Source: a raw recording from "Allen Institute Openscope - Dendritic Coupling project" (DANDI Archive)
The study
Awake head-fixed mice, free to run, watched Gabor sequences and natural movies while two depths of visual cortex were imaged together. It asks whether coupling between apical dendrites and cell bodies depends on how well visual input matches predictions.

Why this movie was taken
It samples pattern violations in anteromedial visual area (AM) of female mouse 641331 (Rbp4-Cre;Camk2a-tTA;Ai93, 183 days). Layer 5 pyramidal neurons express GCaMP6f; brightening reports calcium rises. Left: nominal 15 µm, aimed at apical dendrites. Right: nominal 360 µm, aimed at cell bodies. A bright cell can ghost at the same spot in the other panel. Clip 0-39.56 s, 135 frames, about 0.3 s apart. Gabor sequences ('rotate' block) run throughout: four 0.3 s images, then 0.3 s blank, every 1.5 s. Surprise sequences: 7.8-10.5 and 33.4-39.1 s. Mean running 0-3 cm/s, nonzero only in some 2 s bins between 6 and 28 s. Motion-corrected by the authors; two raw frames averaged, spatially smoothed (more on the right), 3-frame running mean, so single stimulus images are blurred in time. Fixed contrast, separate per panel; no bleaching correction by us. Scale not recorded; view may be rotated or mirrored.

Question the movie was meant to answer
Does fluorescence in either plane change over time, where, and with any relation to regular or surprise sequences, running, or the other plane?

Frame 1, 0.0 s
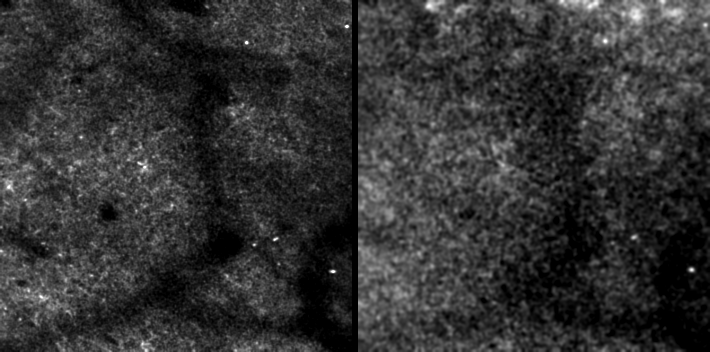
Layer 5 pyramidal neurons span the cortical depth. Their cell bodies and basal dendrites sit deep, where they collect much of the sensory drive, while an apical trunk climbs to a tuft in layer 1, where feedback from other areas arrives. In other work, tuft input can trigger dendritic calcium spikes that promote bursting at the soma, and back-propagating spikes carry calcium the other way. The experiment asks whether a Gabor sequence that breaks the learned pattern changes activity in tuft, soma or their coupling.

At the start of this regular sequence, the superficial plane shows a fine, grainy neuropil with small bright points, probably cut dendritic branches. Branching dark channels are probably pial or penetrating vessels, which exclude the indicator and shade the tissue below. The deep plane is diffuse, without clearly outlined cell bodies, so its signal is probably mostly neuropil and out-of-focus processes; brighter patches along one edge have no obvious superficial match. Several sharp points, and the faint streak in the close-up, recur at the same places in both planes, so they may be ghosts rather than coupled activity. One frame gives only a baseline: brightness here mixes resting calcium with expression level.

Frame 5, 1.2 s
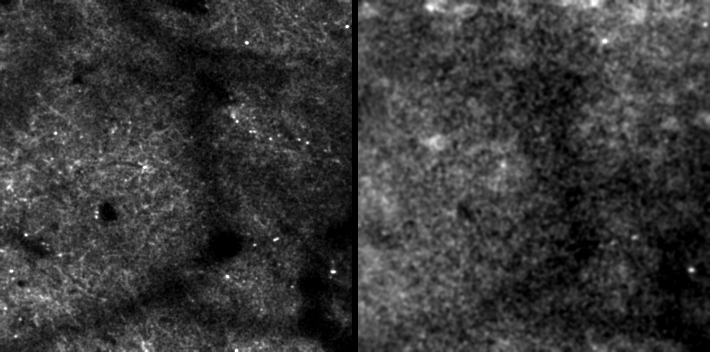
A string of fine processes beside the central vessel in the superficial plane gains calcium as one unit. Its beads start to brighten by 0.9 s and are bright together by 1.2 s, as expected if a thin axon with boutons, or a thin tuft branch, lay along the imaging plane and an action potential or dendritic event invaded all of it. A second set of isolated points, one beside the round vessel profile and others well away from it, rises over the same 0.6–1.2 s; they may be boutons of another axon. The rest of the fine neuropil pattern keeps its form, so a change of focus is not needed. (The opening frame looks grainier only because it averages fewer raw frames.) The neuropil of both planes also brightens slightly together, which could be shared activity.

In the deep plane, a compact patch rises from 0.6 s to 1.2 s while the superficial tissue at that spot stays flat. It is therefore not a ghost and is probably a layer 5 cell body firing. The former streak becomes a point aligned with a bright superficial cluster, which favours ghosting. All this falls within regular sequences, before the scored running, so neither surprise nor locomotion is needed to explain it.

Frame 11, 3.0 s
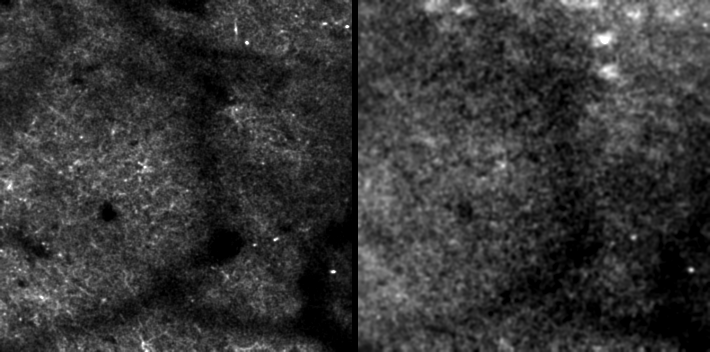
Two neighbouring sites in the deep plane gain calcium, probably layer 5 cell bodies or thick dendrites firing. The upper one broadens and brightens from about 2.1 s around a point that ghosts from the superficial plane; because that superficial point does not brighten in step, ghosting alone does not explain the rise. The lower one starts at 2.4–2.7 s, reaches its peak by 3.0 s and has no superficial signal above it. Their staggered onsets favour separate activation.

Two superficial sites well apart from each other, a short process and a bright point nearer the lateral edge, rise over the same 2.4–3.0 s as the lower deep site. Both are displaced from it, so neither can be its ghost. They could be branches of that cell's tuft, lit by back-propagating spikes or a dendritic calcium spike, but one shared event could also be different neurons responding to common input.

The earlier deep patch fades by 2.1 s, a time course compatible with a GCaMP6f transient. The beaded row dims over 1.5–2.1 s and the points around the round vessel decline more slowly, to near baseline by 3.0 s, so they are separate signals rather than one step of focus. These changes occur during regular sequences.

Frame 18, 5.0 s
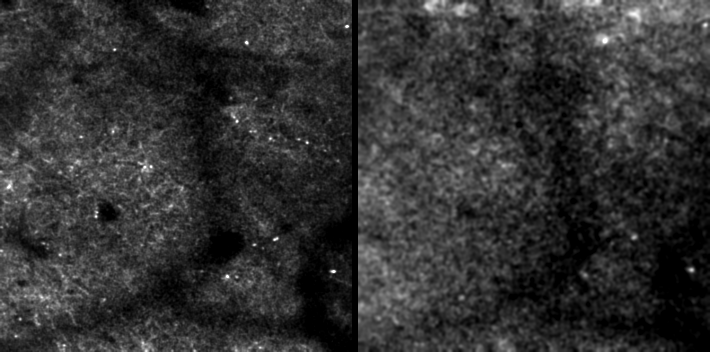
The upper of the two deep layer 5 sites fires again, this time without its neighbour. The pair fades by 3.5 s; the upper site is broad and bright again from 4.1 to 4.7 s and fades by 5.0 s while the lower one stays dark, which shows two separately active compartments. At the deep plane's edge a bright ring with a dark centre also lights from 4.1 to 4.7 s, with nothing superficial above it: the outline expected of a layer 5 cell body whose nucleus excludes the indicator, so at least some somata are in this plane.

The two superficial sites that rose with the lower deep site stay silent now, so they do not simply follow activity in this region. The beaded row returns by 4.1 s, and the points around the round vessel return by 4.4 s, as the same scattered set that lit before. Such recurrence suggests fixed structures, perhaps boutons of one or two axons. A long thin process near the upper deep site appears from 4.1 to 4.7 s, matching that site's timing once; it is offset, so the match does not show that the two are connected. The neuropil of both planes brightens and then dims by 5.0 s. No surprise sequence has occurred yet.

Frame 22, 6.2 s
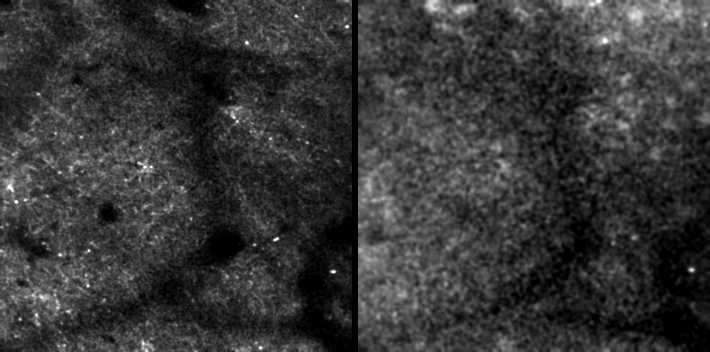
Layer 5 tissue passes through a quiet moment: the recently active processes lose calcium and the neuropil of both planes dims and recovers together. The points around the round vessel decline steadily from 5.0 s to near baseline by 6.2 s, and the beaded row falls to a fraction of its peak by 5.6 s, then stops falling. Gradual loss over about a second, in two sets with different courses, fits calcium decay better than a sudden change of focus, and the surrounding fine neuropil pattern does not change. The deep dark spot aligned with the round vessel varies no more than equally dim tissue elsewhere, so it is no evidence of movement.

Mean brightness in both planes is lowest near 5.3 s and climbs again by 6.2 s, a swing of roughly 4% of the raw signal. It could be input shared by many neurons, although a change in illumination or blood flow would look similar.

By 6.2 s, a short row of superficial points brightens near the tissue edge, probably active boutons or dendrites. A faint deep streak strengthens at the same position, so ghosting is likelier than dendrite–soma coupling. All this precedes surprise and most of it precedes the first running bin.

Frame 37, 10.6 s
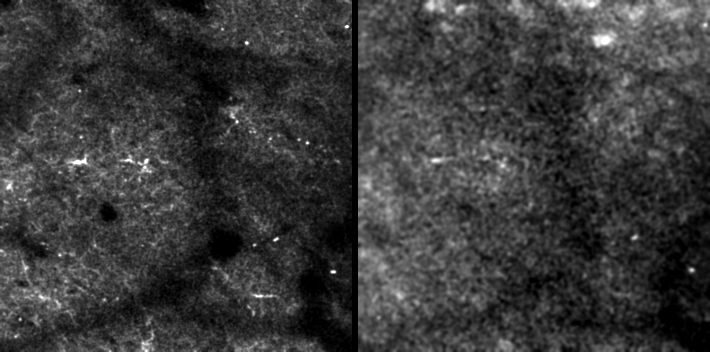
Individual layer 5 branches in the superficial plane gain calcium at different times, which fits local or cell-specific activity. A branched process near the tissue edge, probably tuft dendrite, brightens along several branches together from 6.8 s, peaks around 7.4–7.7 s and fades by 8.3 s; its rise precedes the surprise sequences. Its faint deep copy is probably ghosting, but a deep lateral-edge site that flares at 7.4–8.0 s has no superficial match and is probably a cell body firing.

In the first second or so of surprise, a deep ring with a dark centre lights from 8.0 s, peaks near 8.6 s and fades by about 9.4 s, with nothing superficial above it: a layer 5 cell body, by its outline. A thin lateral process appears by 9.2 s. By 10.0 s, two aligned central segments and another short process below the vessels brighten together, strengthening by 10.6 s; such joint activity could be branches of one tuft or several cells sharing input. The central segments' deep streak is again probably ghosting. The deep site around the ghosted point broadens again from 10.0 s without matching superficial brightening, so it is probably a repeat-firing soma.

The mouse moves slowly from 6 to 10 s (about 3 cm/s), so the later rises overlap both running and surprise, and similar transients during regular sequences leave their cause open.

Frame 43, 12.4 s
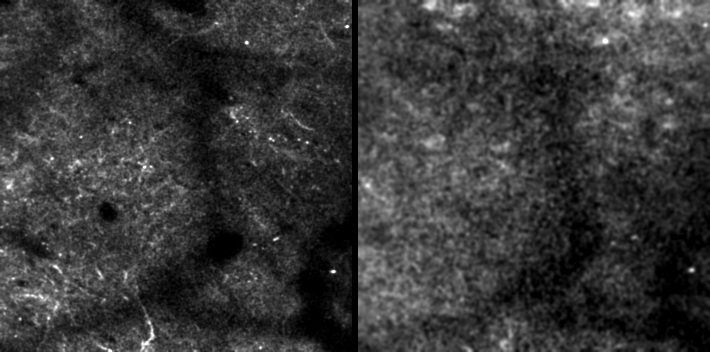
Activity passes between groups of layer 5 branches, probably different tufts, as one set falls silent and others light. The two central superficial segments stay bright to 11.5 s, about a second after surprise ends, then drop sharply by 11.8 s with the short process below the vessels. In the same step, about seven short processes near the lower edge light together and stay bright at 12.4 s. The branched process at the lower edge strengthens to 11.2 s, almost disappears at 11.8 s and returns by 12.4 s; its branches rise and fall together each time, as expected of repeated events spreading through one tuft. The beaded row peaks at 11.2 s and instead fades slowly. The fine neuropil pattern is largely kept through the 11.8 s exchange, so movement of the whole plane is not needed, though a slight shift near 11.2 s remains possible.

Neuropil brightness in both planes peaks at 11.2 s and then falls. The deep streaks follow the central segments in position and time, supporting ghosting, and the broad deep site shrinks to its ghosted point, as a somatic transient would. A faint deep patch visible by 12.1 s lies where the first patch fired at 1.2 s, so it may be the same cell. No running is scored from 10 to 12 s.

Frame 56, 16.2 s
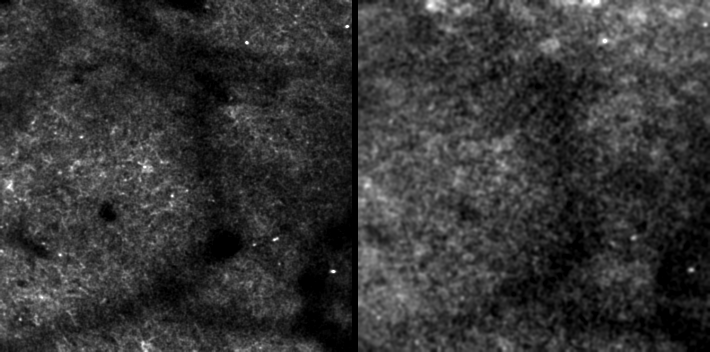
Separate layer 5 compartments in the deep plane, probably cell bodies, fire in turn, while the superficial plane loses most of its bright branches. A compact deep patch, faint at 12.4 s, brightens sharply by 13.6 s, peaks around 14.2 s and is nearly gone by 15.1 s. It sits where the first deep patch lit at 1.2 s, and the superficial tissue above it stays flat, so it is probably one soma firing a second, stronger burst. Another site, near the lateral edge, brightens at 13.3–13.9 s and again at 15.1–15.6 s, and one near the ghosted point rises from 15.4 s, is brightest at 15.9 s and is still bright at 16.2 s. None has a superficial match, and their staggering indicates separate activation.

In the superficial plane, the branch at the lower edge, probably tuft dendrite, completes a third transient and is gone by 13.3 s, while the group of short processes lit at 11.8–12.4 s drops by 12.7 s. A long thin process lights only near 15.6 s, as the deep site near the ghosted point rises; a single coincidence at a displaced position does not show tuft–soma coupling.

Neuropil in both planes keeps rising and falling every few seconds. All of this occurs during regular sequences, with slow running scored from 12 to 16 s.

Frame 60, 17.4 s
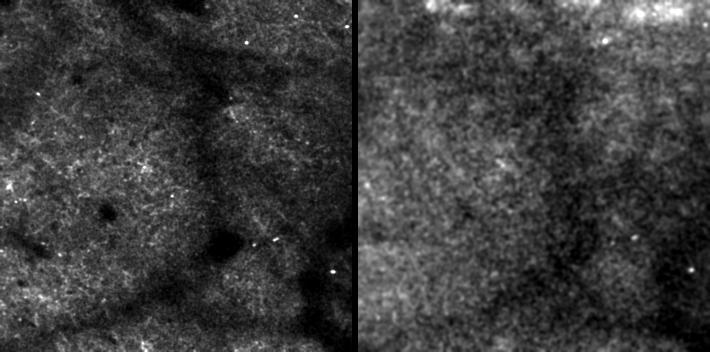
Layer 5 compartments at the edge of the deep plane gain calcium as an earlier active site decays. The compact patch near the ghosted point falls to less than half its peak by 16.8 s and keeps declining to 17.4 s, a tail of more than a second that suggests a burst rather than a single spike. A broader edge region then brightens, clearly by 17.4 s, perhaps from one or more cell bodies firing. A superficial point strengthens at the matching position from about 16.8 s. The deep signal is far broader than that point, so ghosting alone is unlikely, but a point without a visible branch does not establish tuft–soma coupling.

Over the same second the neuropil of both planes brightens together, from a trough at 16.5 s to a peak at 17.4 s, so part of the rise is shared across the whole field; shared input, illumination or blood flow could each contribute.

A small central deep streak sharpens by 16.8 s under a superficial cluster that does not brighten in step. It could be local activity, though the overlap keeps ghosting possible. Another superficial point, probably a bouton or cut dendrite, appears far from these sites by 16.8 s. Regular sequences continue and no running is scored, so neither surprise nor locomotion is required.

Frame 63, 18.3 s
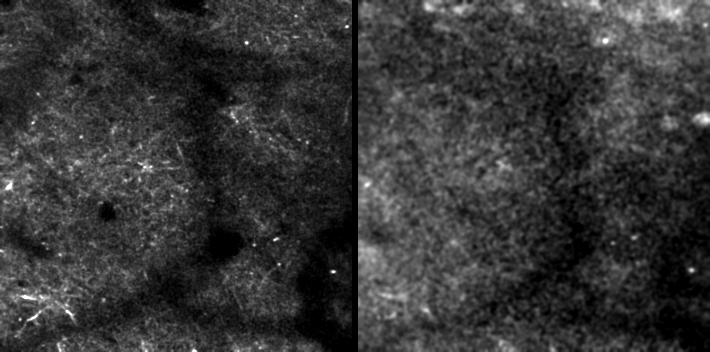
A branched layer 5 process near the lower edge of the superficial plane, probably tuft dendrite, gains calcium along several branches at once. It is absent at 17.7 s, clearly lit by 18.0 s and still bright at 18.3 s. Fast, joint brightening would fit a dendritic calcium spike or back-propagating action potentials, but these frames cannot tell the two apart. The faint deep streaks at the same position are probably its ghost.

In the same step, two compact deep patches appear near the lateral edge. The much brighter outer one lies where a site flared at 7.7 s, so the same compartment, probably a cell body, is active again; the superficial signal there is at most faint. They lie far from the lit branches, so coincident timing does not show tuft–soma coupling.

Other fine superficial processes, around the central cluster and at the lower edge, light in this step. Many processes are gained and almost none lost, and overall neuropil brightness is falling, which favours activity in a group of neurons. The fine neuropil pattern does change more at 18.3 s than at almost any other moment, though only slightly, so a small, brief axial movement remains a real alternative. Regular sequences continue and no running is scored, so neither surprise nor locomotion is required.

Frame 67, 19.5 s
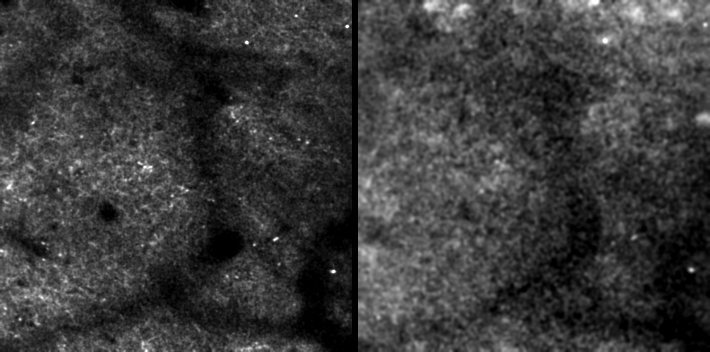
The layer 5 tuft event ends and its branches lose their signal almost together. The branched process at the lower superficial edge stays bright to 18.6 s, drops sharply by 18.9 s and is lost by 19.2 s, and the distant fine processes that lit with it fall in the same step. The three-frame mean stretches an event of about 0.3 s into a plateau of three frames, so this is the course expected of one short calcium transient with fast GCaMP6f decay. A small, brief axial movement around 18.3 s could also have brought these processes in and out of focus.

The bright outer deep patch falls by 18.9 s but climbs again by 19.5 s, while the superficial branches stay dark. That separate second rise fits renewed firing, probably of a cell body, and shows that the patch is not tied to those branches. The inner deep patch fades.

Nearby, a faint ring emerges from 19.2 s, possibly a cell body with an indicator-poor nucleus, though it barely exceeds the neuropil texture. The branch's deep streaks fade with it, supporting ghosting. Neuropil brightness in both planes reaches a trough at 18.6 s and then recovers. Regular sequences continue and no running is scored, so neither surprise nor locomotion is required.

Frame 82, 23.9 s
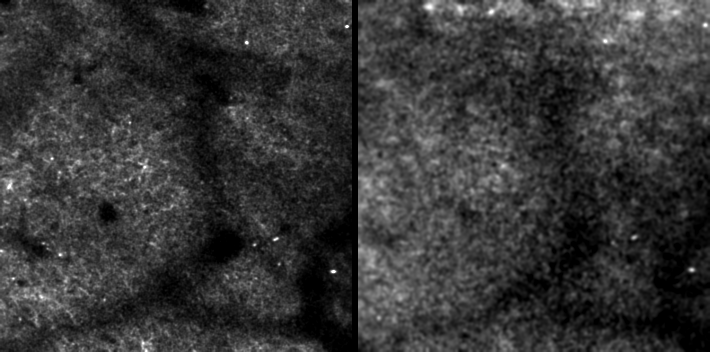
Layer 5 cell bodies, or thick dendrites, fire one at a time in the deep plane while the superficial plane is nearly silent. The outer lateral patch stays active to 20.1 s, completing its second transient, and is lost by 21.0 s along with the faint ring. A compact patch toward the deep plane's edge is absent at 21.8 s, peaks at 22.4–23.0 s and falls to about a third by 23.9 s, compatible with a GCaMP6f transient after a short burst. From 23.3 s another compact deep site at the edge brightens strongly and is at its height by 23.9 s. The superficial tissue opposite both is flat, so neither is a ghost.

In the superficial plane, the beaded row brightens only weakly at 20.1 s, a fraction of its earlier peaks, and few other structures change between 20 and 24 s. Deep firing without visible superficial events would fit somatic spikes that fail to invade the tuft, as about 40% of somatic events did in V1 layer 5 cells [PMC6974354], but the tufts of these cells may lie outside the field.

Neuropil in both planes still swells together, near 20.1 and 22.2 s. The central deep streak lies under the superficial cluster, so it is probably largely ghosting. Regular sequences continue; only very slow running is scored, from 22 s.

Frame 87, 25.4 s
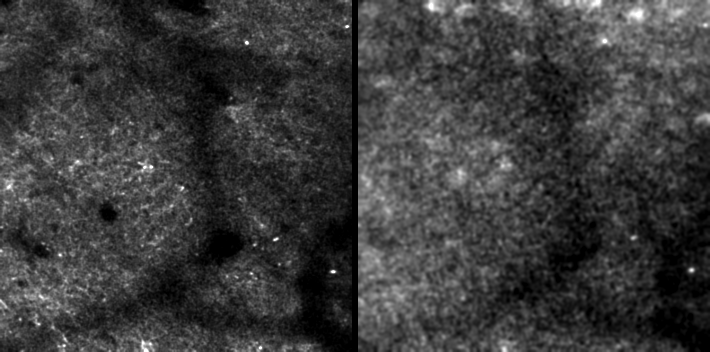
Several deep layer 5 compartments, probably cell bodies or thick dendrites, gain calcium in sequence. The edge site that lit at 23.3 s declines from 24.2 s and is gone by 25.1 s. A small central deep site emerges by 24.5 s and softens by 25.4 s. A neighbour, faint at 24.8 s, becomes a compact patch by 25.1 s and is still brightening at 25.4 s, with flat superficial tissue above it. Their staggered onsets favour separate activation. The third central site, which broadens from 25.1 s, lies under a superficial cluster that brightens in the same step, so it remains largely explicable by ghosting rather than dendrite–soma coupling. The outer lateral patch, active at 7.7 and 18–20 s, brightens weakly again by 25.1 s.

At about 25.1 s the superficial plane gains a handful of separate points beside the central vessel and below the vessels, and loses almost none. The neuropil of both planes is rising at the same time and its fine pattern does not change, so these points are better read as boutons or cut dendrites becoming active during a field-wide rise than as structures brought into focus. Regular sequences continue, so surprise is not required; only very slow running is scored.

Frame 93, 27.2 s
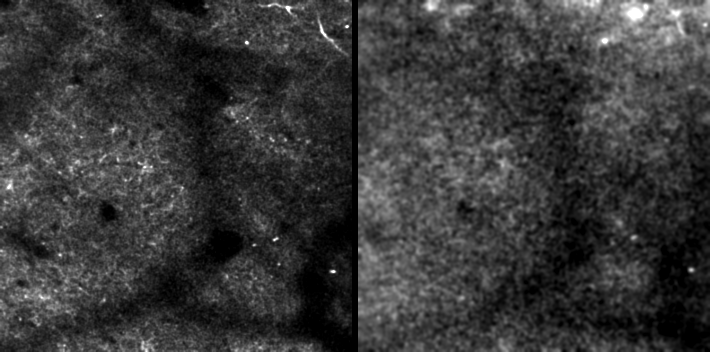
Layer 5 tuft branches at the upper edge of the superficial plane probably gain a large calcium signal. Two long, smooth processes are absent at 26.3 s, faint at 26.6 s and bright along their visible lengths by 26.9–27.2 s. With the three-frame mean, this ramp could be one rapid onset. A dendritic spike or back-propagating action potentials would fit, but slow sampling cannot separate them. Little else in the superficial plane changes in the same step, which argues against a focus shift.

A deep streak copies the more lateral process and is probably its ghost. A compact deep site nearby also brightens from 26.9 s, close beside the position of the other branch. It was already present at 25.4 s without that branch, so it may be a cell body, but possible added ghosting leaves coupling unproven.

Earlier, another deep site, probably a soma, brightens at 25.7 s, peaks at 26.0–26.3 s and largely fades by 26.6 s, without a superficial match. It is the site that fired at 1.2 s and near 14.2 s, so one cell has now been active three times. Neuropil in both planes peaks near 26.0 s and falls by 27.2 s. Surprise is not required; slow running (about 2 cm/s) is scored from 26 s.

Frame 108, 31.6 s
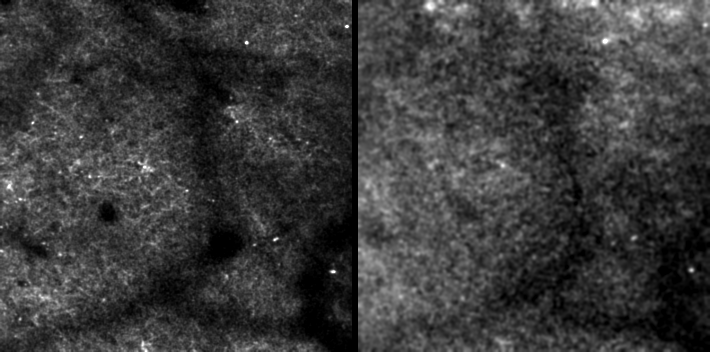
A deep layer 5 site and two superficial sites displaced from it become active together for the second time. At 29.5–30.1 s the lower of the two neighbouring deep sites, probably a soma, lights with the short superficial process and the bright lateral point, the same three that rose together at 2.4–3.2 s. All are silent when the upper deep site fires at other times. Their separate positions exclude ghosting, and few other structures change, so this is the best candidate for tuft and soma of one neuron. Two coincidences cannot exclude common input.

The two long tuft branches at the upper superficial edge are much dimmer by 27.8 s and gone by 28.6 s, compatible with GCaMP6f decay. The compact deep site near them stays bright at 27.8 s, when the branch beside it has almost vanished, so ghosting no longer explains it well; it is probably a cell body, and fades by 28.6 s. A deep site at the upper edge flares near 28.3 s.

The beaded row brightens within about 0.6 s, by 28.3–28.6 s, then declines over three seconds. This fast rise and slow fall is the signature of calcium in one process. A narrow dark deep channel at 31.6 s lasts a frame or two, too briefly to interpret. Changes after 28 s occur without scored running or surprise.

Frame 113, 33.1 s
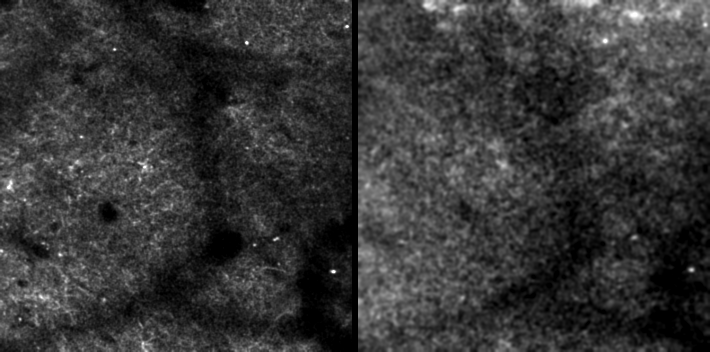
Layer 5 activity is low, apart from a brief event in two thin superficial processes. Below the vessels, two smooth, curved processes, absent at 32.2 s, appear together by 32.5 s and are still lit at 33.1 s. The points and neuropil around them do not change, so they are probably tuft dendrites that gained calcium rather than structures brought into focus; the three-frame mean would stretch one short event to about this length. Their parallel timing would fit two branches of one tuft, or two cells.

The beaded row meanwhile completes the slow decline that began after its 28.6 s peak, reaching baseline by about 32 s, as calcium decay would. A separate point appears near the upper vessels by 32.5 s, probably a bouton. The fine neuropil pattern shows no step between 31.9 and 32.2 s, and the changes in the deep plane's dark channel and spot are no larger than noise in such dim tissue, so the frames give no good evidence that the cortex moved.

A compact deep patch near the upper edge brightens from 32.2 s, perhaps a cell body firing. The central deep streak remains largely explicable by ghosting. Neuropil brightness in both planes falls to a trough near 33.1 s. The next surprise has not begun and no running is scored.

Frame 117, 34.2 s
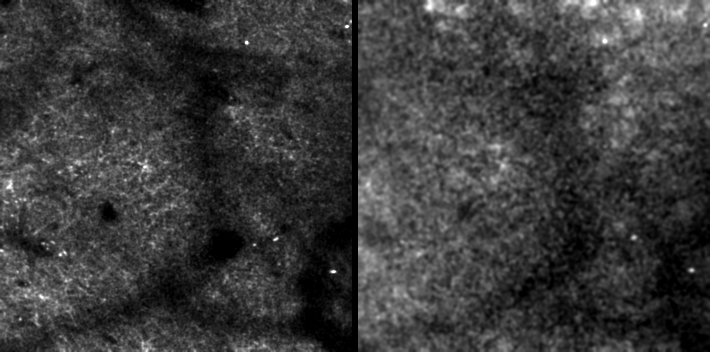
Both planes brighten together as surprise begins, but only as they have done repeatedly in regular sequences. Neuropil brightness climbs from a trough at 33.1 s, just before the first surprise image, to a peak at 34.2 s; its size and timing fit the irregular rise and fall of about two to four seconds seen all along, so it is not evidence of a surprise response. Individual layer 5 processes show no clear burst: few superficial structures are gained or lost.

The two curved processes below the vessels are gone by 33.4 s, about 0.9 s after they appeared, as expected at the end of a short calcium transient. Two isolated points also dim, and faint points emerge beside a dark vessel near the lateral edge from 33.7 s, probably boutons. The fine neuropil pattern is otherwise unchanged, so no shift of focus is needed.

In the deep plane, the compact patch near the upper edge fades by 33.7 s, compatible with the end of a somatic transient. A small patch beside the lower ghosted point appears at 33.7 s and is lost by 34.2 s, barely above the neuropil texture. The central streak gains a second point by 34.0 s beneath the persistent superficial cluster, so ghosting remains likely. Neither plane gives evidence of tuft–soma coupling.

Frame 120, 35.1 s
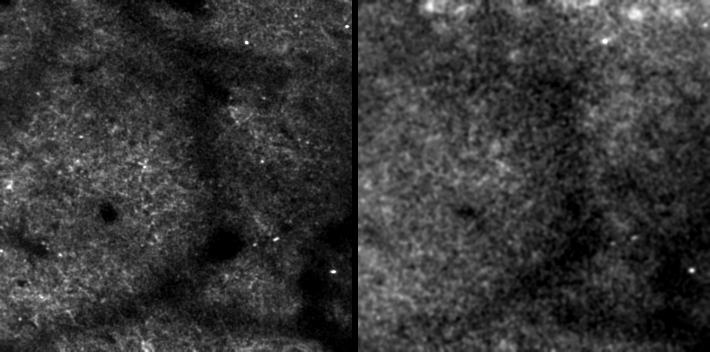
Layer 5 neurons show no clear collective response as the surprise sequences continue; activity is sparse and the shared neuropil signal falls. Mean brightness in both planes declines from its peak at 34.2 s to 35.1 s, as it has after every earlier peak. In the superficial plane, the points that had just emerged beside the lateral-edge vessel mostly fade by 34.8 s. By 35.1 s, one or two isolated points, probably boutons or cut dendrites, appear beside the central vessel, without visible branches linking them. The fine neuropil pattern stays the same, and the deep dark spot, though more compact at 35.1 s, is dim enough for noise to do this, so these changes are not good evidence of brain movement.

A diffuse deep patch lateral to the central vessel weakens by 35.1 s while a site near the upper edge brightens, both close to the limit of the neuropil texture. They may be decaying and rising calcium in separate compartments. The upper of the two central deep points fades by 34.8 s although the superficial cluster above persists, so ghosting from that cluster explains it less well than I suggested. No superficial process tracks a deep site convincingly enough to suggest tuft–soma coupling.

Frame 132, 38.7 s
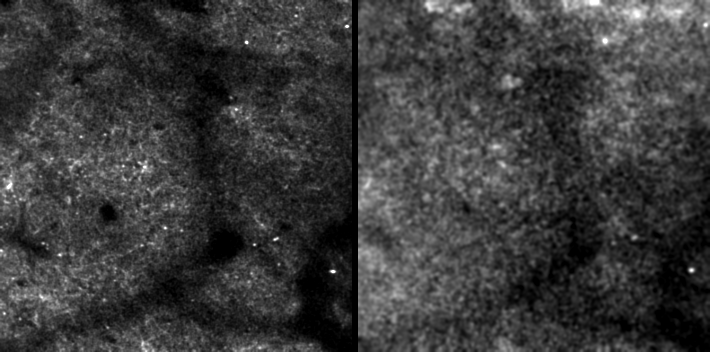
A deep layer 5 compartment, probably a cell body, gains calcium late in the surprise sequences, after the quietest stretch of the clip so far. A compact patch beside the central vessel's shadow is absent at 37.5 s, clear from 38.1 s and bright at 38.7 s. The superficial tissue opposite is flat, so it is not a ghost. It is not the nearby site seen at 35.1 s, which has faded by 36.3 s. Between 35 and 38 s almost no other layer 5 process in either plane lights, although every sequence breaks the pattern.

The neuropil of both planes sinks to a trough near 37 s and then brightens together to 38.7 s. Superficial points around the central cluster, below it and across the vessel become easier to see in this rise; once the shared change is allowed for, few stand out, so activity or gain common to the field explains them better than a shift of focus. The lower central deep point persists under the cluster, so ghosting remains likely there; its upper neighbour returns at 38.7 s without a clear match.

The deep patch rises more than four seconds after surprise begins, and similar patches arose during regular sequences, so a surprise response is not established.

